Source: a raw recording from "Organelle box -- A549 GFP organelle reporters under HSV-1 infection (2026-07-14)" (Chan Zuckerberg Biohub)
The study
Live A549 human lung adenocarcinoma cells, each well carrying one GFP-tagged organelle marker, are left uninfected or given mCherry-tagged herpes simplex virus 1 (HSV-1) at MOI 3 and imaged every 3 h on a spinning-disk confocal.

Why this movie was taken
It is one field (well C3, virus added) of a collection pairing organelle reporters with infection; this marker has 32 infected fields and 18 uninfected control fields. It was not chosen for what it shows. Top left: GFP-tagged ATG101 (autophagosome formation sites), maximum projection that may not span the whole cell depth. The name is doubtful: the pattern matches EDC4 (P-bodies) on other plates, so lines may have been swapped. Top right: label-free phase, one plane. Bottom left: viral mCherry, a signal that fills infected cells, one plane. Bottom right: Hoechst (DNA), one plane. Seven frames, 0 to 18 h after virus addition; 0.351 µm per pixel. Fluorescence is reduced in size, with gamma 0.7 and fixed contrast; bright parts can saturate. There is no correction for bleaching, drift or focus. Cells can move, divide or detach unseen between frames.

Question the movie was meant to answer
Do the GFP marker's pattern, cell shape, nuclei and viral mCherry signal change over 18 h after virus addition, and if so, when and in which cells?

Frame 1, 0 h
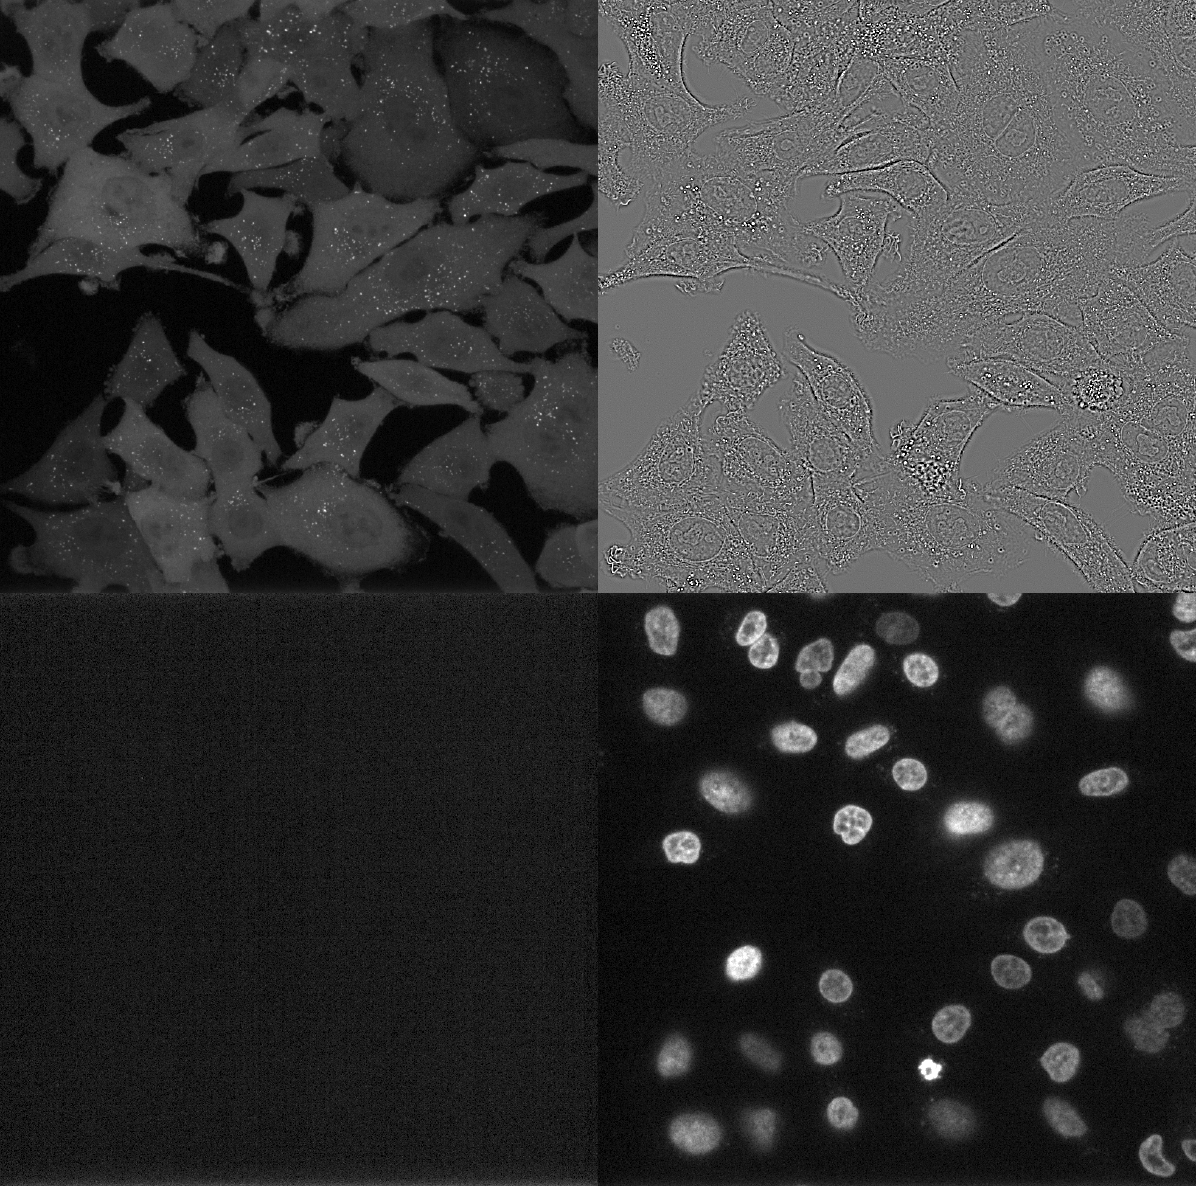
These A549 cells are spread, adherent lung carcinoma cells going about ordinary growth, and no viral product is detectable yet. The GFP marker fills their cytoplasm and gathers into small, scattered puncta, with number and background varying from cell to cell. If the tag is on ATG101, a subunit of the ULK1 complex that starts autophagy, the puncta would be sites where autophagosomes form; if the line is really EDC4, they would be P-bodies, where decapping factors and repressed mRNAs collect. Pattern alone cannot settle this, and many puncta before infection takes hold would fit either.

HSV-1 is known to release its genome into the nucleus, express genes in a cascade, replicate DNA in nuclear compartments and, through its vhs nuclease, degrade mRNA; it also blocks autophagy through ICP34.5. Either marker could therefore respond.

The mCherry panel shows only background, as expected before viral genes are expressed, so entry cannot be judged. Most nuclei are smooth, oval and in interphase, some lobed or closely paired, as is common in this aneuploid line. One compact, very bright DNA body lies beside a heavily granular cell, probably a dying or mitotic nucleus, and too early to blame on the virus. Open gaps leave cells room to migrate.

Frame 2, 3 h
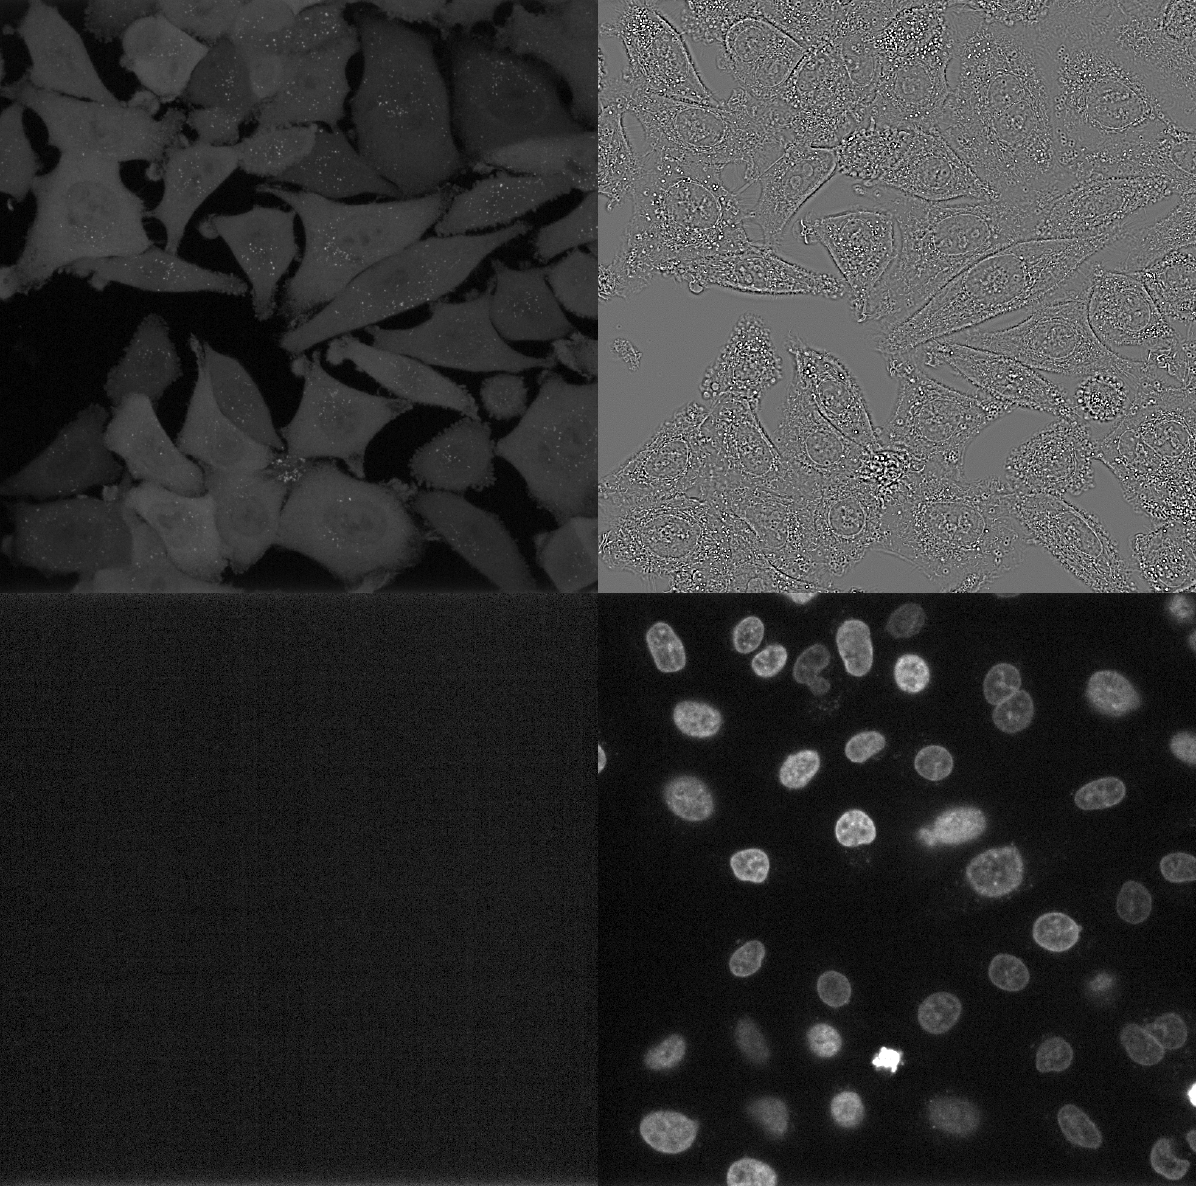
The cells now hold fewer and fainter GFP puncta: puncta per cell area drop by about 40%, while their diffuse cytoplasmic signal dims only slightly, so marker may have shifted partly from assemblies to the soluble pool. The loss spans most cells but is uneven, and several still have distinct puncta. Uninfected fields of the same marker lose about 20 to 50% over these 3 h, so the fall is not specific to infection. A handling or medium effect relaxing P-bodies or autophagy sites, or bleaching of small bright puncta, would explain it without vhs or any other viral product.

No mCherry rises above background, so viral reporter expression is not yet detectable. Cells keep migrating and reshaping but cover no more area than at 0 h, whereas uninfected cells spread into their gaps, so an early check on spreading is possible. Most nuclei remain intact, with no clear virus-type chromatin rearrangement; one has a small protrusion of uncertain cause.

The compact DNA body is probably a dead cell's nucleus rather than a mitosis: it is still condensed and has shifted with its granular remnant, while the cell beneath keeps its own oval nucleus.

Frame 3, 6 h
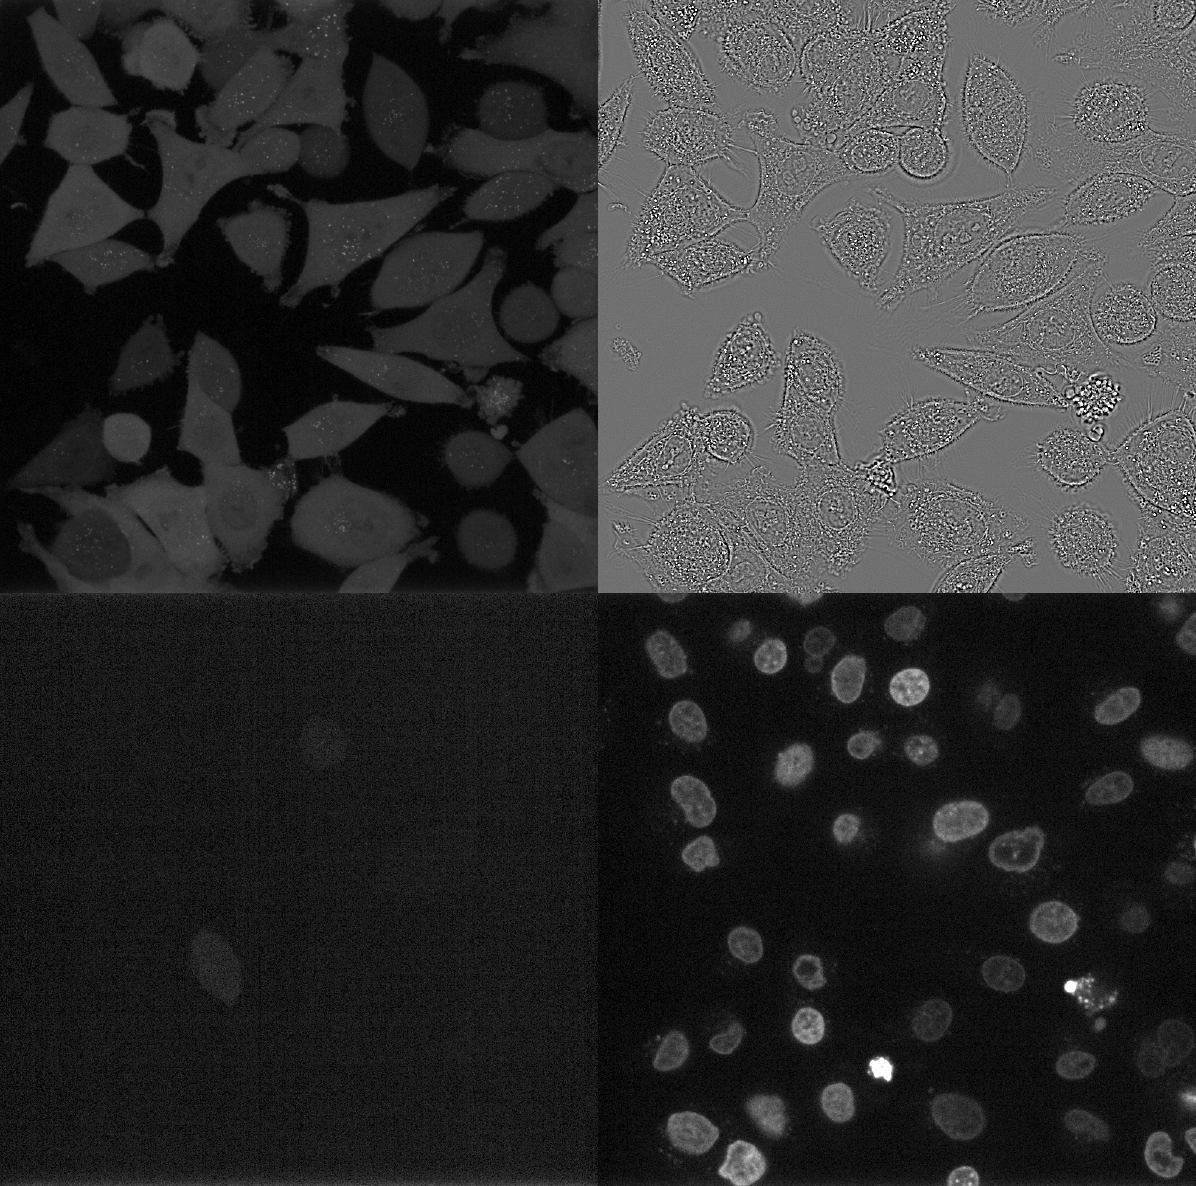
Infection is now reaching detectable viral expression: two cells show faint mCherry, a third is barely above background, and most still show none. The brightest, a spindle-shaped cell at the edge of the central gap, has a nucleus whose DNA forms a rim around a dark centre. HSV-1 replication compartments are known to push host chromatin outward (PMC6832731), so this is probably the same process. The barely positive cell has a larger nucleus that is also hollowing, so chromatin displacement and the first reporter are detected in the same frame.

Many cells are retracting and rounding, leaving wider gaps and thin retraction fibres: cell cover falls from about 74% to 54% of the field, and several nuclei are smaller or indented. Uninfected cells spread further over the same hours, so the retraction goes with added virus; cytoskeletal and adhesion changes from early infection could explain it even in cells without detectable reporter. Several rounded cells have mostly diffuse GFP, while some spread neighbours keep puncta, but puncta per cell area hardly change from 3 h.

One cell already round and granular at 0 h has broken into blebs with fragmented, condensed DNA, consistent with apoptosis; it lacks mCherry and its rounding predates any viral effect, so infection may not be the cause.

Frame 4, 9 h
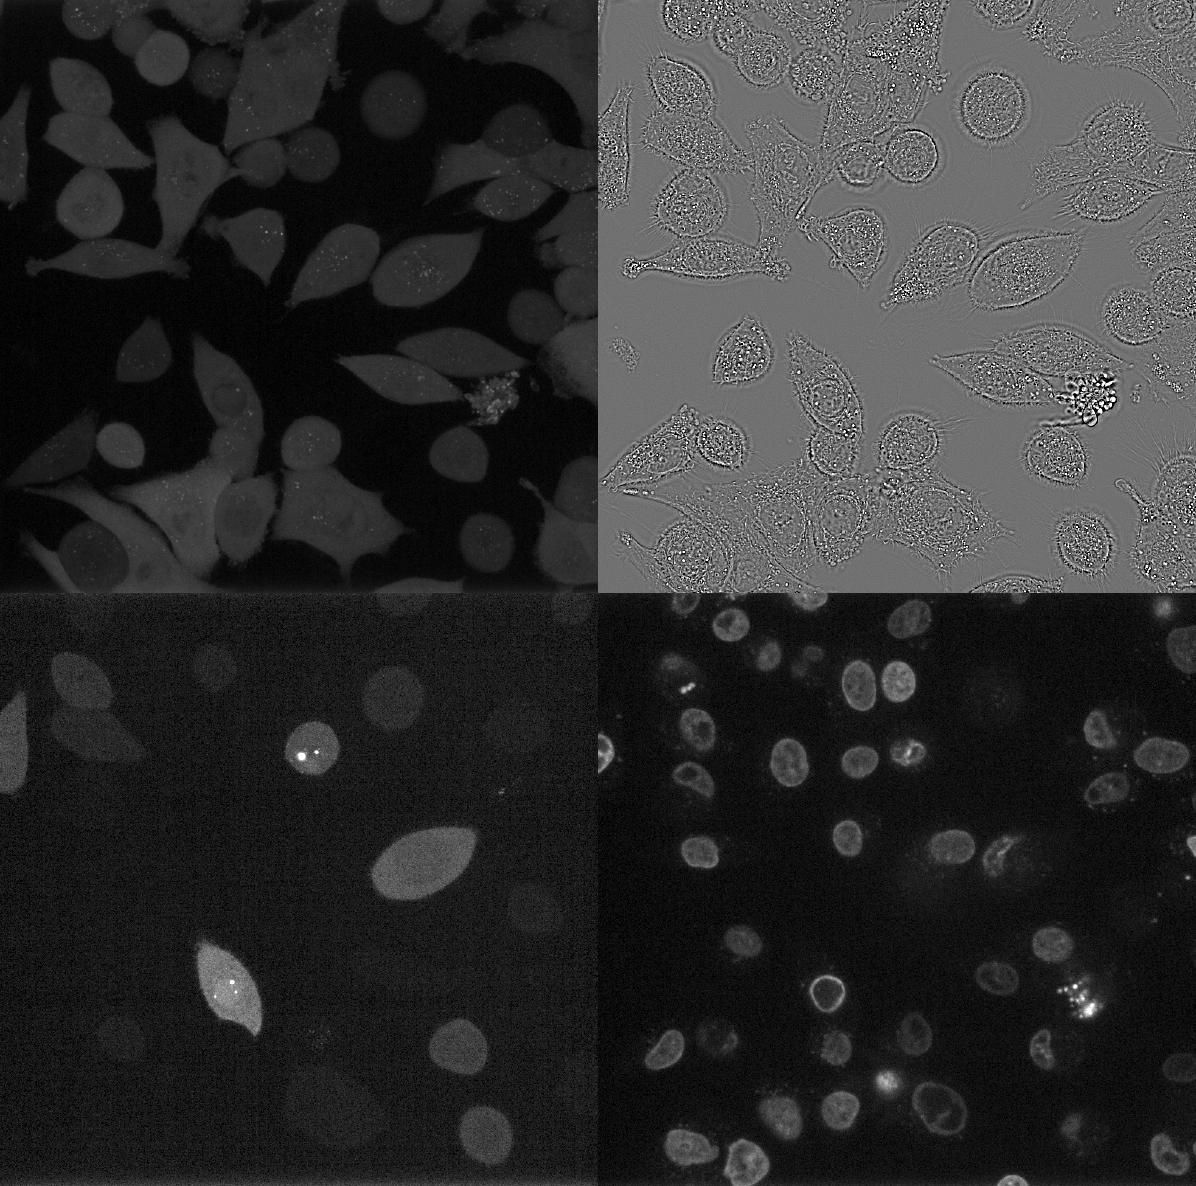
Viral gene expression is accelerating and remains asynchronous: about a dozen cells are now mCherry-positive, against three at 6 h. Onset differing by more than 3 h between cells is known for HSV-1 (PMC5671993). The first two positive cells are still among the brightest, and each now has compact mCherry foci over its nucleus. These may be viral protein collecting at replication or assembly sites, though a single plane cannot prove they lie inside.

Nuclear remodelling has advanced. The central spindle cell's DNA is now a complete thin rim, and another large nucleus, in a faintly positive cell, is hollowed. The large cell that was barely positive at 6 h is now bright, with its DNA in an irregular crescent in this plane, consistent with growing replication compartments and with a nucleus being pushed aside. Its GFP puncta, scattered at 6 h, have begun to gather next to that nucleus, while puncta are sparse in other positive cells, so the marker's response differs between infected cells.

More cells round up, some with little mCherry, so rounding may precede detectable reporter or have another cause.

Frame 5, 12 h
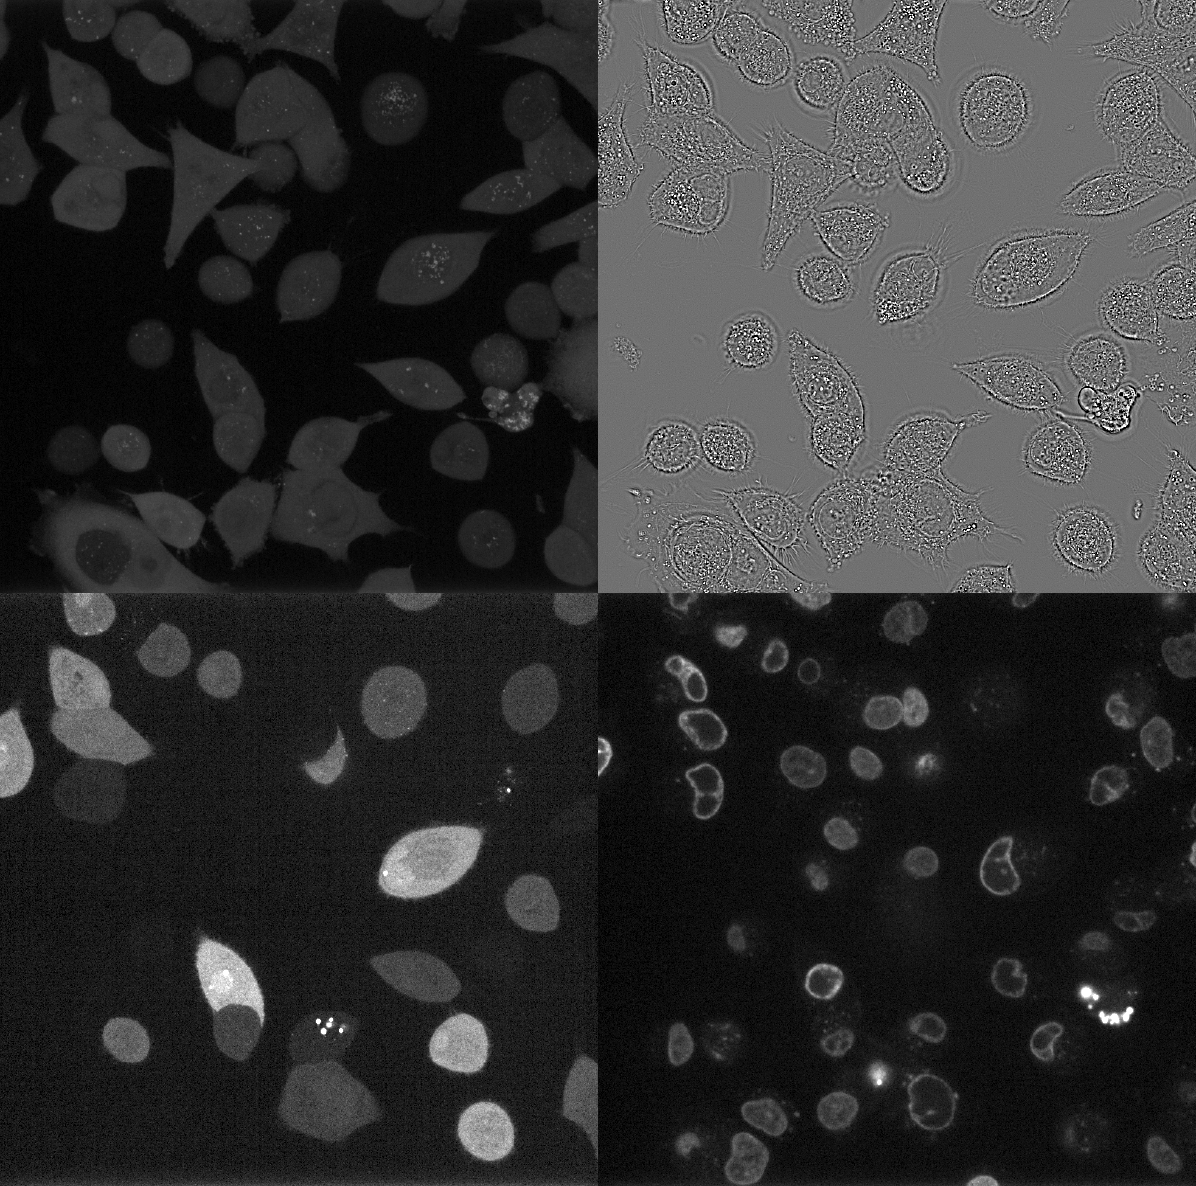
Viral expression now spreads and intensifies: more than 20 cells are mCherry-positive, and most already positive at 9 h are brighter. In the central spindle cell, the foci have given way to a large patch over the rimmed nucleus, so tagged viral protein is probably building up in an expanding replication compartment. Two other cells concentrate bright mCherry foci in the nuclear region with little or no diffuse signal; in one of them the nucleus has also hollowed.

Chromatin margination now affects many cells: about 9 of 30 measurable nuclei are hollow rims, against 2 at 9 h, including a cluster of positive neighbours, and uninfected fields show none at this time. In other cells HSV-1 compartments enlarge about tenfold between 6 and 11.5 h as chromatin is displaced (PMC6832731). Many mCherry-negative spread cells keep textured nuclei, which links the change to infection.

The marker is not simply dispersing. GFP puncta cluster centrally in a round cell that was faintly positive and nearly diffuse at 9 h, and brighten beside the nucleus in the crescent-nucleus cell. There they occupy an mCherry-poor zone against the nucleus's concave side, so the crescent probably reflects cytoplasmic indentation as well as compartment growth. Clustering could mean P-body-like assembly, stalled autophagy sites or trapping among gathered membranes.

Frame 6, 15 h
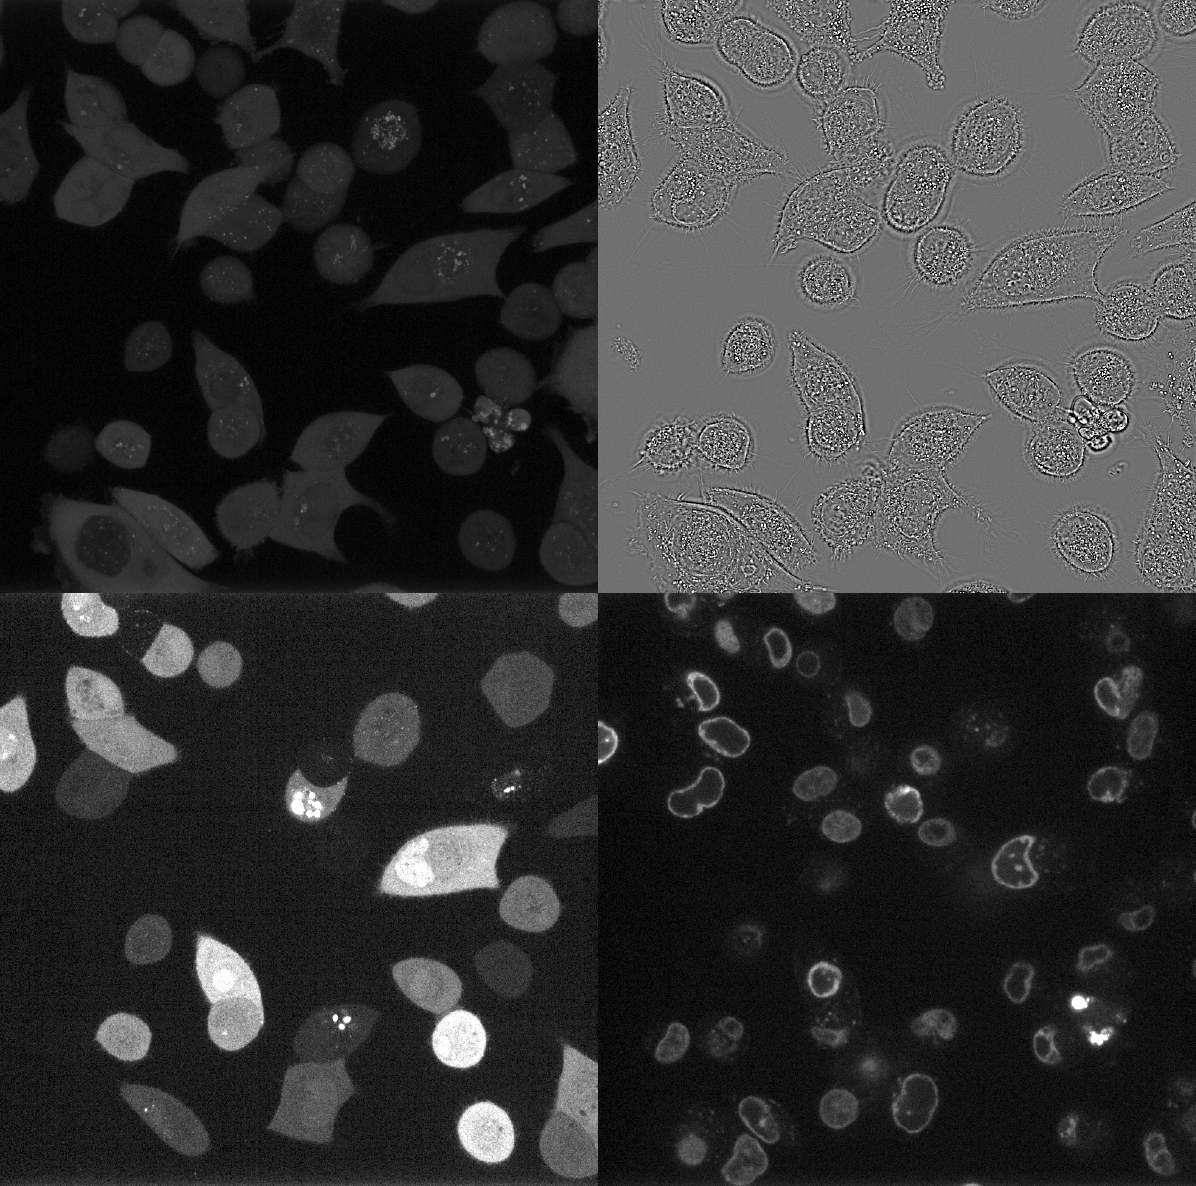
Viral protein production is entering a late phase with strong nuclear accumulation. In the crescent-nucleus cell, mCherry that was a small focus and a faint haze at 12 h now fills most of the DNA-poor nuclear interior. The central spindle cell's patch has condensed into a round body inside its DNA rim. A positive cell wrapped around a dim neighbour shows a cluster of bright foci over its clumped nucleus; it is probably the early round cell that had foci at 9 h, so these may have been out of plane at 12 h rather than new. Tagged protein, perhaps capsid, is probably accumulating at replication and assembly sites. More cells turn weakly positive, including that dim neighbour, which has a small focus, and a round cell beside the crescent-nucleus cell whose nucleus is starting to hollow. One cell with early foci stays dim overall, so progress differs between cells.

The GFP cluster grows and brightens in the round cell and persists in the mCherry-poor hollow beside the crescent nucleus. Faint Hoechst speckles lie in both areas, as they do in some uninfected cells, but few coincide with the puncta, so gathered lysosomes are possible without explaining the GFP itself.

Small mCherry dots line the borders of two dim cells touching bright ones, possibly released virus on their surfaces. The apoptotic cell has separated into rounded bodies.

